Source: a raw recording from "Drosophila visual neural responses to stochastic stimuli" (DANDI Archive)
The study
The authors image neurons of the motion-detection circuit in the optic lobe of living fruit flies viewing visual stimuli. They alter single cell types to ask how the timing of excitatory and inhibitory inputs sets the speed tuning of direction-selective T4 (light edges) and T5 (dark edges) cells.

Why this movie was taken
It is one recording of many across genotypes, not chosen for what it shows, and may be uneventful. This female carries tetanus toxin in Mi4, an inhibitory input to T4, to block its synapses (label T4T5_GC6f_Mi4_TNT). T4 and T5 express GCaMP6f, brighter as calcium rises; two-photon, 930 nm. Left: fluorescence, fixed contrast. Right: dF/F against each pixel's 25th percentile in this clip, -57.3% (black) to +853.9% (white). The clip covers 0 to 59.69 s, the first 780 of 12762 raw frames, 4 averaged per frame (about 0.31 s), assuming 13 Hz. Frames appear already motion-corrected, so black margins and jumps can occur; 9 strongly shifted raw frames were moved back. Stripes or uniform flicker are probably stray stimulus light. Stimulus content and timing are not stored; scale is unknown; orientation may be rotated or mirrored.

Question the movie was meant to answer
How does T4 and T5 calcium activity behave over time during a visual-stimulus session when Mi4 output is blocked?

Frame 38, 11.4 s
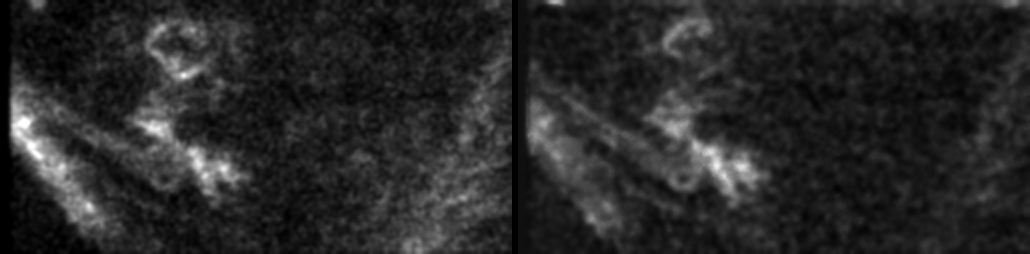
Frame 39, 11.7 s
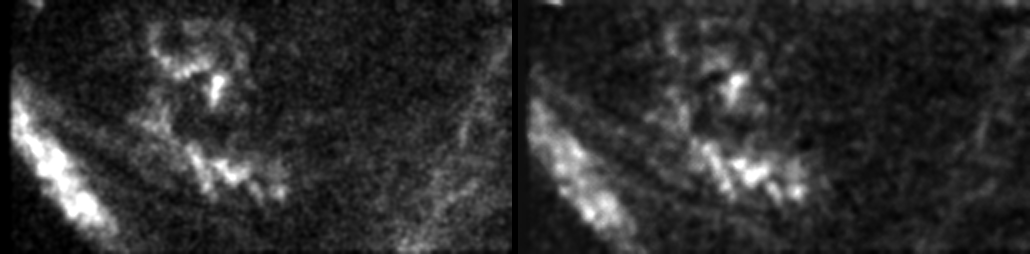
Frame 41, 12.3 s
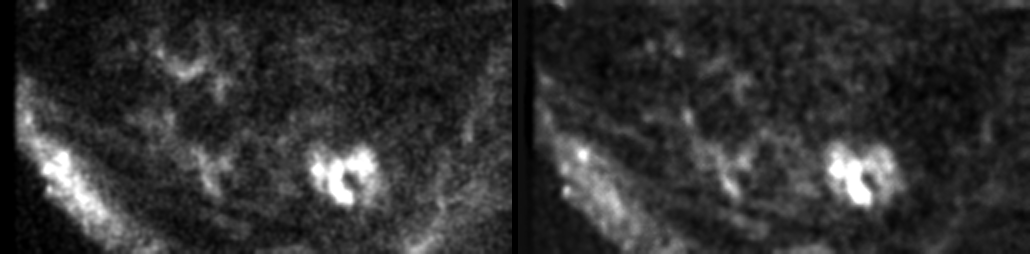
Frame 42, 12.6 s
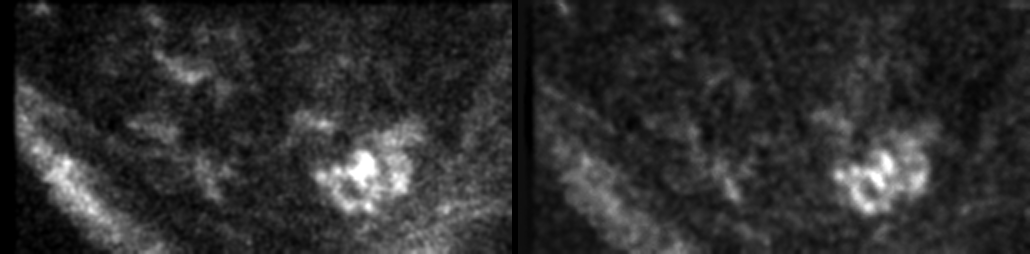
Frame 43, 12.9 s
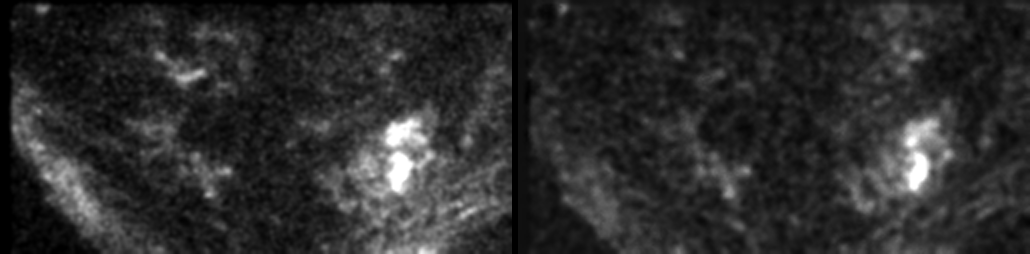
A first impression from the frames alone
A band that responds to brightening in either direction but hardly at all to darkening. Seen: the band rises strongly in the 11-13 s and 34.8-36.6 s responses, when background light rises, and barely or not at all in the two weaker ones, when it falls. The branched lanes respond in all four. Inference: the band is probably T4 dendrites in medulla layer 10, where all four direction types mix. That would be the compartment where missing Mi4 input acts, and it could be separated from T5 without a new driver line.

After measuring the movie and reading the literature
An edge band answers brightening, barely dimming
In this fly, a band of nerve tissue at the edge of the picture lit up for both of two bright-edge sweeps in opposite directions and only weakly for one of two dark-edge sweeps, as expected if it holds the input branches of the fly's known brightness-motion cells (T4).

Limits first. There is no layer marker, no T4-only driver and no clear band in either control movie, so neither the anatomical name nor any effect of Mi4 block can be tested here. The clip has two light and two dark events, in two opposite directions.

T4 cells detect moving light edges and T5 cells moving dark edges. Both send axons to the lobula plate, but T4 dendrites lie in medulla layer 10 and T5 dendrites in the lobula (established). A driver labelling both should show one compartment preferring brightening, one preferring dimming, and one mixing them. Is the band at the tissue edge the first?

The stimulus is not stored, but its light leaks into the recordings, rising around 10.2 and 36.6 s and falling around 22.5 and 48.3 s. The dark corner here follows that schedule, r = 0.89 at zero lag. Activity crosses the lanes left to right in the first pair of events and right to left in the second, so these are most likely moving edges.

The band rises by 305% and 348% for the two light edges, 53% and 22% for the two dark ones; the last is within noise, the other is small but real. An outline made only from quiet frames gives OFF/ON 0.09, against 0.32-0.67 for the movie's six other segments. Registration, removal of shifted frames and use of unclipped pixels leave 0.07-0.08. None of 1,489 responsive band pixels prefers dimming, and the two sweeps drive it about equally. Activity runs along the band and reverses with the sweep.

With the blind outlines, a similar band is clear in 2 of 5 other flies (OFF/ON 0.06 and 0.07), both with altered Mi4. A third, Mi4 toxin, responds clearly to one light event only. The CT1 control is too noisy and the Mi1 control has none. OFF-dominated segments in three movies show that the measure can find the opposite.

T4 dendrites in M10 fit best, about 85%. Against certainty, presumed lobula plate areas in two other flies are equally ON-dominated, so polarity alone does not identify dendrites. Here position, weak direction preference and the contrast with the lanes carry the argument.

The nearest paper opened, a review, already states that T4 responds to light edges with little or no response to dark ones. What remains is an example in Mi4-altered flies. The source paper could not be opened; its abstract does not mention this.

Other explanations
1. Lobula, T5 dendrites: predicts OFF preference; the band's OFF/ON is 0.07-0.09, and OFF-dominated segments exist elsewhere. About 3%.
2. A lobula plate layer of terminals: polarity alone cannot exclude it, since lobula plate areas in other2 and other4 are ON-dominated too. Against it: no strong direction preference, position beyond a fibre-crossed gap, and 0.09 against 0.32-0.67 for the six other segments of this movie. About 8%.
3. Stray light or display: the light lasts about 12 s and adds about 8 units; the response is a brief transient of 513-653 units that travels, and is unchanged in unclipped pixels. About 1%.
4. Motion or focus: registration, and dropping frames 115-117, leave the result. About 1%.
5. Mi4 block causes the ON preference or the lack of direction preference: not excluded by the data, because the clear repeats (2 of 2) have altered Mi4 and the CT1 control is too noisy. Known T4 physiology makes it unnecessary. About 2%.

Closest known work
Nearest: PMC7069908 (review; passages read). Same: T4 responds selectively to moving ON edges with little or no OFF response, T5 the opposite (citing Maisak et al. 2013); T4 joins medulla layer 10, T5 the lobula, to the four lobula plate layers. Differs: the passages read show no mixed-driver edge-polarity map of the dendrite layer and no Mi4 block. What is left as new: only this example in Mi4-altered flies, not a new principle.
PMC5582866 (passages read). Same: T4 dendrites in the most proximal medulla layer, ON/OFF split. Differs: intact circuit; direction selectivity about 0.8 per lobula plate layer.
PMC8769539 (passages read). Same: GCaMP6f in T4/T5, ON and OFF edges. Differs: axon terminals only.
PMC13211874 (passages read). Same: T4/T5 GCaMP6f with inhibitory inputs blocked. Differs: C2 and C3, not Mi4; extracted ROIs are axon terminals.
PMC5047565 (passages read). Same: T4/T5 terminal imaging. Differs: diagonal motion.
Maisak et al. 2013 itself was not opened.

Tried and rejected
Came out against my earlier reading: with outlines blind to responses, the CT1 control band (other4) reaches only 1.0 and 2.3 SD, so my claim that a control shows the band is withdrawn. Polarity as a sufficient label for dendrites: rejected, as two other flies have ON-dominated lobula plate areas. 'Not at all' for dark edges: rejected for OFF1. 'Either direction' as all directions: rejected; only two opposite sweeps. Wave reversal in other flies: seen in other3, not resolved in other5, and in other4 only ON2 is graded. Stray light, motion and clipping: tested and do not explain it. The regions in a check were drawn after seeing the polarity maps; a check replaces them as the test of recurrence. A guessed id opened an unrelated dental article and was discarded.
Averaging and display: four raw frames are averaged (0.31 s), which blurs timing, but all waves span several positions and one of them about 1.1 s; the raw values come from an 8-bit clipped display; the excerpt is 780 of 12,762 raw frames. None of these would create a polarity difference of this size, but the excerpt limits the number of repeats.

